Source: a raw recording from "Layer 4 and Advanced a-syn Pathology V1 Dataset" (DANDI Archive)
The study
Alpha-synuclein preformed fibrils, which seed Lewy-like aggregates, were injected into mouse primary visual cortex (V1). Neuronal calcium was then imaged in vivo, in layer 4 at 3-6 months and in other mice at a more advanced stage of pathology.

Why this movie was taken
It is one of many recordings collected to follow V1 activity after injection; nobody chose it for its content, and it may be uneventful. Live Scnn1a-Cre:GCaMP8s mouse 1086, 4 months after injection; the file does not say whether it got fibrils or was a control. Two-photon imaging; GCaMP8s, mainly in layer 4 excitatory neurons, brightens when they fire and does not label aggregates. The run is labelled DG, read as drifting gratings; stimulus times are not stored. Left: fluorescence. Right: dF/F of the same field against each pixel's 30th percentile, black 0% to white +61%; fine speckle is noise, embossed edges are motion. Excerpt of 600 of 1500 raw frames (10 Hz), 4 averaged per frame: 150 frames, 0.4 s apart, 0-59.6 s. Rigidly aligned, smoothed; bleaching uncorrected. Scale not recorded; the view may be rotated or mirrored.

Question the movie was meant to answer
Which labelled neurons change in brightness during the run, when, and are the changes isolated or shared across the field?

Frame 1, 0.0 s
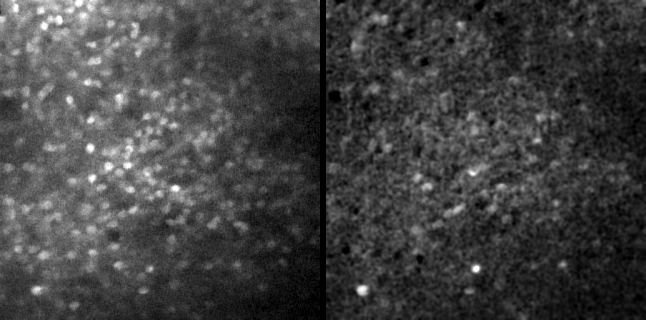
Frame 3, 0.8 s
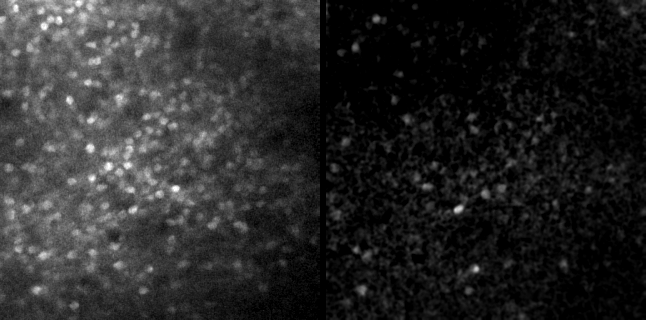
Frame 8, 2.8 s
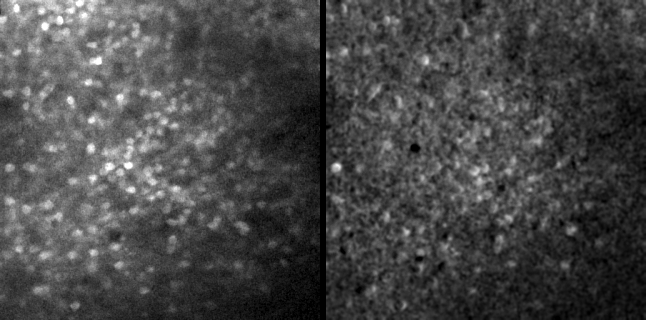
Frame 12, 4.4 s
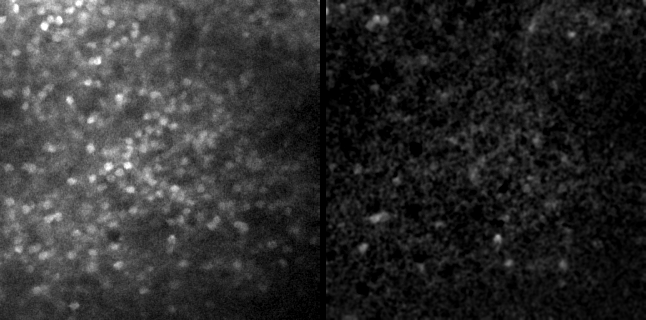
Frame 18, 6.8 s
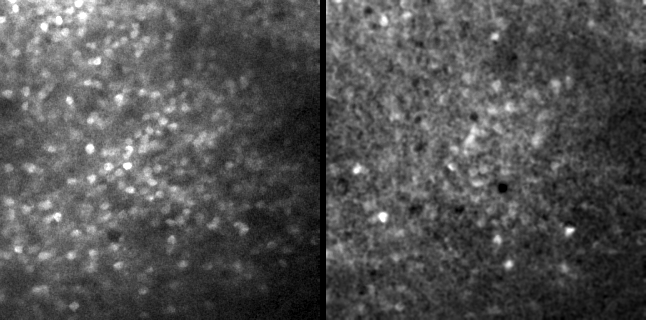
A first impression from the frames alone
Activity pattern at the start seems to return about 32 s later, or eight beats. At 32.0 s several of the neurons raised at 0.0 s reappear in the same places: the oblique-row members, including the beat-following neuron at its lower end, a soma to one side of the row, and the strongly active neuron near the lower edge. Two other pairs with nearly the same lag also resemble each other. At 6.8 and 38.8 s the two strongest diffuse rises both favour the upper and middle field over the lowest part. At 8.4 and 40.0 s the same two upper somata stand out. If gratings were shown, eight directions at 4 s each in fixed order would give this lag, which would make orientation tuning partly recoverable without a stimulus log. The match is incomplete: the second strong neuron of 0.0 s is not evident at 32.0 s, the lower neuron active through 10-27 s does not return at 42-59 s, and 15.2 s does not resemble 47.6 s. The row also recurs at 40.8-45.6 s. The comparison was made after the fact, so it is only a lead.

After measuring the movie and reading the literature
Visual neurons repeat one pattern every 32 seconds
In one visual-stimulus run, the mix of active neurons in mouse visual cortex changes with a 4-second beat and repeats once, eight beats (32 seconds) later; one other mouse clearly does the same, which suggests that an eight-item stimulus list was shown in a fixed order.

Layer 4 visual neurons prefer particular grating directions, so a short list shown repeatedly in one order should make the active set come round with the list. The first reader suspected this from the frames at 0 and 32 s.

Three things could not be tested: there is no stimulus log, each item is seen at most twice in this 60-s excerpt, and the two grating runs of this mouse are different fields.

What is seen: the field pulses every 3.97 s. After removing each cell's mean pulse, the field mean and slow drift, cycles eight beats apart resemble each other more than cycles at any other spacing. My first tests averaged overlapping windows and flattered the result; with non-overlapping cycles the corrected p is 0.0027 (worst 0.008), eight beats is best in 10 of 10 phases, and 4-6 of 6 cycles choose the partner eight beats later. The effect is a small bias in about 67% of 274 cells, strong in only 9, and survives heavy neuropil removal.

Of the reader's three example pairs, only 0.0/32.0 s stands out (best of 134 frames); 6.8/38.8 s ranks sixth and 8.4/40 s twentieth. Row members, side soma and lower-edge soma are raised at both 0 and 32 s, while the second strong soma falls from 0.64 to 0.14. The upper bias of diffuse rises is general.

Of four other grating movies, one (mouse 1087) passes the same strict test, two lean towards eight beats without passing, and one (1965) shows nothing. The spontaneous run of the same field has no 4-s pulse and eight is never its best lag, but its uncorrected lag-8 p is about 0.02 and it yields 2-3 of 6 matches, as many as the two leaning movies. Those two therefore add little.

Other analyses disagreed or were weak: response amplitude alone was not significant, a scan with phase means removed showed no peak but is biased, and single-frame matching favoured 32 s only modestly (16 of 140 frames).

The best explanation, inferred, is an eight-item stimulus list of 4 s each in fixed order. Gratings are inferred from the label. Cycles 16 s apart are not alike, which argues against a simple 45-degree series. Averaging and alignment were the same in the spontaneous movie, so processing does not explain the repeat.

The nearest opened paper (PMC6971207) showed eight directions to the same cell type in pseudo-random order. What is new is only that this dataset's missing trial structure can be partly recovered in two recordings. It says nothing about fibrils. The full 150-s files would settle it.

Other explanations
1. Chance or after-the-fact selection: about 4%. The example pairs were chosen post hoc and 2 of 3 are unremarkable. Against: strict corrected p at most 0.008 in two different mice.
2. Shared 4-s beat alone: not sufficient. Mean beat removed; 28, 36 and 40 s stay low.
3. Slow drift, bleaching or arousal: about 5%. For it: detrending gives a broad hump near 30-34 s even in the spontaneous run. There, uncorrected lag-8 p was 0.004-0.007, 0.02 in the strict test, and 2-3 of 6 cycles chose the +8 partner, as many as in 1155 and DG01. So the match counts in those two weak movies are not evidence. Against: eight is best in 0 of 10 phases in the spontaneous run, its corrected p is 0.14, and the main peak is sharp at 32.0 +/-0.4 s.
4. Motion: about 1%. Shifts do not repeat at 32 s (r=-0.01, 0.12) and the peak survives regression on shift. Out-of-plane motion was not measured.
5. Neuropil or regional response: contributes. Neuropil itself repeats at 32 s (corrected p 0.014-0.037), but the somata still do after 10 neuropil components are removed.
6. Random order with coincidental repeat: about 4%; a repeat limited to these two passes is not excluded.
7. Processing (4-frame averaging, alignment, smoothing, codec, excerpt): about 1%. It could blur timing to 0.4 s but would not make cell-specific repeats. The spontaneous movie had the same processing and has neither the beat nor a best lag of eight. The excerpt does limit us to two passes.
8. Intrinsic or pathology-driven rhythm: about 1%; treatment is unknown.

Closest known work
Nearest: PMC6971207 (opened). Layer 4 Scnn1a-Cre V1 neurons with GCaMP6f, eight grating directions, 3 s + 5 s grey, six repeats. Same: cell type, eight-item set, tuned responses. Differs: pseudo-random order, 8 s per item, one-photon endoscope, no fibrils, known stimulus times.
PMC6448874 (opened): two-photon V1, eight directions, 3 s + 5 s, five repeats, order random and unique to each experiment; anaesthetised. Same: repeatable tuned responses. Differs: order and timing known.
PMC8643497 (opened for passages): striatal alpha-synuclein seeding and cortical dysfunction in vivo; no match for 'grating', 'visual stim' or 'direction'.
PMC8397766 (abstract only): grating responses stable across sessions.
LEFT AS NEW: only that this dataset's unrecorded stimulus cycle, eight 4-s items, can be read from the imaging.

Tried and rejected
Same cells across the two runs of 1086: different fields.
Peak-minus-trough amplitude per cycle: lag 8 was the highest of lags 2-11 in main but not significant (corrected 0.33); not significant after correction in any movie.
Per-phase mean subtraction frame scan: biased against 4-s multiples, no 32-s peak in any movie.
Common order across mice: inconclusive.
Synthetic sequence added to 80 cells of the spontaneous movie: made lag 8 the best only at 1 sd, so failure in 1965 is not proof of absence. Mouse 1965 has 20-s and 44-s slow peaks instead.
Shuffle calibration on the spontaneous run: 7.5% of 40 tests at p<0.05, none below 0.005, so slightly lenient.
Random half-populations (100% lag 8 in main, 100% in 1087, 97% in 1155, 86% in DG01, 0% in 1965, 27% spontaneous) share the same 60 s and are not independent replicates.
Soma values in checks: several positions wrong (title bar of the contact sheet not subtracted); replaced by a check.

